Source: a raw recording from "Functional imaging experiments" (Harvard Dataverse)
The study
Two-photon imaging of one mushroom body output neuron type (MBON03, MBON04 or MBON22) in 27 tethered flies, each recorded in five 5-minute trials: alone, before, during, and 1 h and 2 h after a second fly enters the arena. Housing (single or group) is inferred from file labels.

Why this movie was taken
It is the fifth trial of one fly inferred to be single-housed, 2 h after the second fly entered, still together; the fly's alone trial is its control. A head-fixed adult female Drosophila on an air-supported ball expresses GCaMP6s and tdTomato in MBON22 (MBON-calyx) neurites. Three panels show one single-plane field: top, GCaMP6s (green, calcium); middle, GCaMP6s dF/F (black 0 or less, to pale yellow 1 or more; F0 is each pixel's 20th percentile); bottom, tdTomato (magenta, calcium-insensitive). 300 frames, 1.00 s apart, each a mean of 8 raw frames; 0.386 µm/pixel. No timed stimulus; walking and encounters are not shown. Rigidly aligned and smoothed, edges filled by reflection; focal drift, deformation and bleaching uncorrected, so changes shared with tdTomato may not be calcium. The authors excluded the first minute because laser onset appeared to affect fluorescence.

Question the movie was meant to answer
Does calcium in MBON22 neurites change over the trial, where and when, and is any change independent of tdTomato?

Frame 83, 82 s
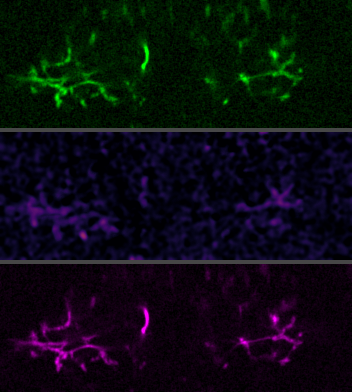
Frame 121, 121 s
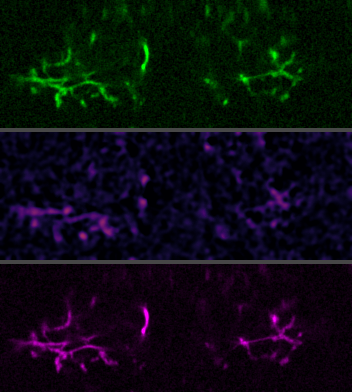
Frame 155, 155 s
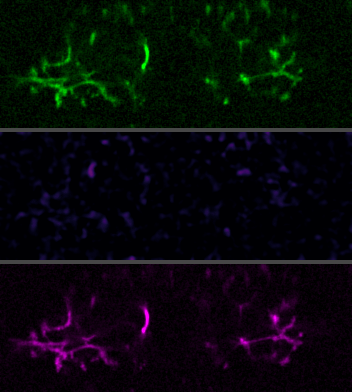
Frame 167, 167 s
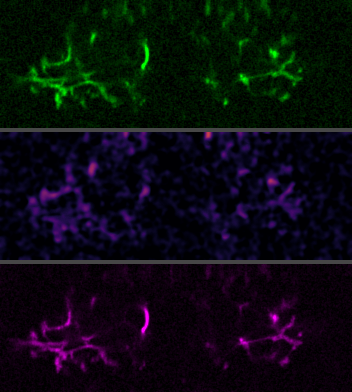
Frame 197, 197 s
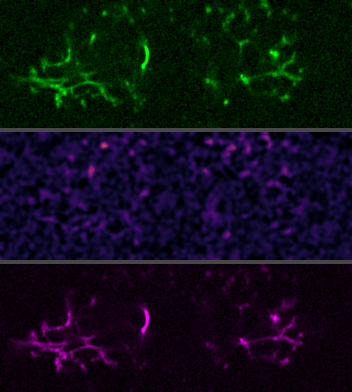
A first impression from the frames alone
The two arbors share small, second-scale GCaMP6s fluctuations that tdTomato does not explain. From the notes' measurements: GCaMP6s relative to tdTomato varies by 3-4% (SD) in each arbor, correlates at 0.91 between them, depends weakly on depth and is absent from the background. Lows occur at about 67, 108, 158, 211 and 225 s. The isolated neurite does not follow, which argues against laser or detector drift. Known: each hemisphere has one MBON-calyx cell. Inference: common input, mutual coupling or a brain-wide state sets both cells' calcium at once. The arbors also share head motion and the ratio's noise sources, so residual movement is not excluded.

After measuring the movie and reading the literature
Two MBON22 arbors share one calcium signal
In all five recordings of one fly, two patches of labelled nerve branches brightened and dimmed together, most likely through calcium, but each cell of this type is known to send branches to both sides of the brain, so this does not show that two separate cells are synchronised.

Not testable here: which cell each arbor belongs to, whether a GFP control would be flat, and whether the signal follows walking or contact. Everything comes from one fly.

MBON22 (MBON-calyx, MB-CP1) reads out Kenyon cells near the mushroom body input. The first reader saw its two arbors share small calcium changes and inferred that two hemispheric cells are driven together.

The shared fluctuation is there. After the excluded first minute the GCaMP6s/tdTomato ratio varies by 3-4%, and the sides correlate at 0.87, against a shifted-trace maximum of 0.22. Fourteen of 15 left lows are low on the right. Removing twenty components of tdTomato motion, tdTomato brightness and background from green leaves 0.89.

It repeats in all four other trials, including alone, at 0.93-0.96 and two to four times the amplitude; 31 of 31 left lows match on the right. The main movie is the weakest example. Its slow ratio rise comes from falling tdTomato with flat green.

One supporting claim fails. The isolated neurite follows in the other four trials (r 0.78-0.84; 30 of 31 lows). In the main movie it follows at 0.73 when all its pixels are used but only 0.51 in a noisy trace without clipping.

Some measurements cut the other way. tdTomato is also shared between arbors, strongly in the other trials, and 21 of 46 lows coincide with a tdTomato low. Labelled puncta, my control for a gain artefact, are clean only in after-1h and partly follow in two trials. I therefore put calcium at about 90%, not certainty.

The two-cell reading is untested. Published anatomy gives each MB-CP1 neuron terminals on both sides of the brain (PMC4273437), so arbors on opposite sides can hold the same axons. Noise-corrected correlation is 0.95-1.00 in five of five movies, as one shared source would give. Against this, three movies show a small reproducible left-right difference (1.0-2.4% of variance), and the branches look smooth, like dendrites. Arbor centres 74-77 um apart look close for two calyces, but that comparison is from memory. I give shared branches about 60% and two co-driven cells about 30%.

Averaging eight raw frames hides lags below about 1 s; smoothing cannot bridge the arbors. The source paper was not found, and the record is silent on this. What is left as new is modest: spontaneous shared activity in MBON22 branches of one fly, with an ordinary anatomical explanation available.

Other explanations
1. Two separate cells, one per side, held together by common input, coupling or brain state (reader's reading): not excluded, ~30%. For: walking-related global activity is published (PMC10168698); small reproducible left-right difference in 3 of 5 movies. Against as a requirement: bilateral terminals of one cell, noise-corrected r 0.95-1.00. State drive may also act on shared cells.
2. Residual motion or focus, ~7%. For: tdTomato is shared between arbors and 21 of 46 lows over the five movies coincide with a tdTomato low. Against: green residual r 0.89-0.98 after motion regressors in 5 of 5; the other lows have no tdTomato partner. A GFP control is the missing test.
3. Laser, detector or ambient light, ~2%. For: backgrounds fluctuate together (r 0.87-0.97); top puncta partly follow in alone and during (r 0.56, 0.66; slopes 0.25, 0.33). Against: in after-1h reliable puncta (split-half 0.63) have slope 0.03. In the main movie the puncta's own variation (5.9%) exceeds the shared signal (3.65%), so they are a poor control there.
4. Shared ratio noise, <1%: arbors use different pixels; green alone gives r = 0.72 here, 0.95-0.97 elsewhere.
5. Processing: each frame averages 8 raw frames, so zero lag means only below about 1 s. Smoothing cannot bridge the gap between arbors. The single focal plane and rigid alignment can impose common motion, not tested beyond rival 2. Contrast and gamma are fixed within a movie.

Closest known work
NEAREST OPENED: PMC4273437 (Aso 2014, passages): anatomy of MBON22/MB-CP1, number 1, bilateral crepine terminals. Same cell type; no calcium recording in the passages read. Left as new: spontaneous shared fluctuations in MBON22 arbors in one fly, which this anatomy could largely explain.
PMC7909955 (passages): lists MBON22 in the connectome; no activity in passages read.
PMC6063995 (passages): MB-CP1 dendrites in calyx and pedunculus, Kenyon cell input; anatomy.
PMC10168698 (abstract and two passages): walk-related global activity; no MBON22 in passages read.
PMC4273436 (passages): MBON-calyx drivers and behaviour.
Not opened, abstracts only: PMC6395010, global increase with walking; PMC13537232, larval interhemispheric integration of odour.

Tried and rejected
10 and 20 tdTomato PCs, per-arbor tdTomato and backgrounds as regressors: correlation persists in 5 of 5. No background subtraction: unchanged. High-pass widths 3-30 s and thirds of each trial: persists. Circular-shift null: far below. Independent left-right difference: reproducible in 3 of 5 movies but 1.0-2.4% of variance; weak or absent in after-1h and after-2h. Duplicate frames: none. Haze near neurites: r 0.02 here but 0.30 in during. Inner right processes follow only partly (r 0.45-0.60 with left halves here), perhaps low signal or other labelled processes. Top puncta as a gain control: clean only in after-1h. Behaviour alignment: not possible. Geometry argument rests on remembered anatomy.

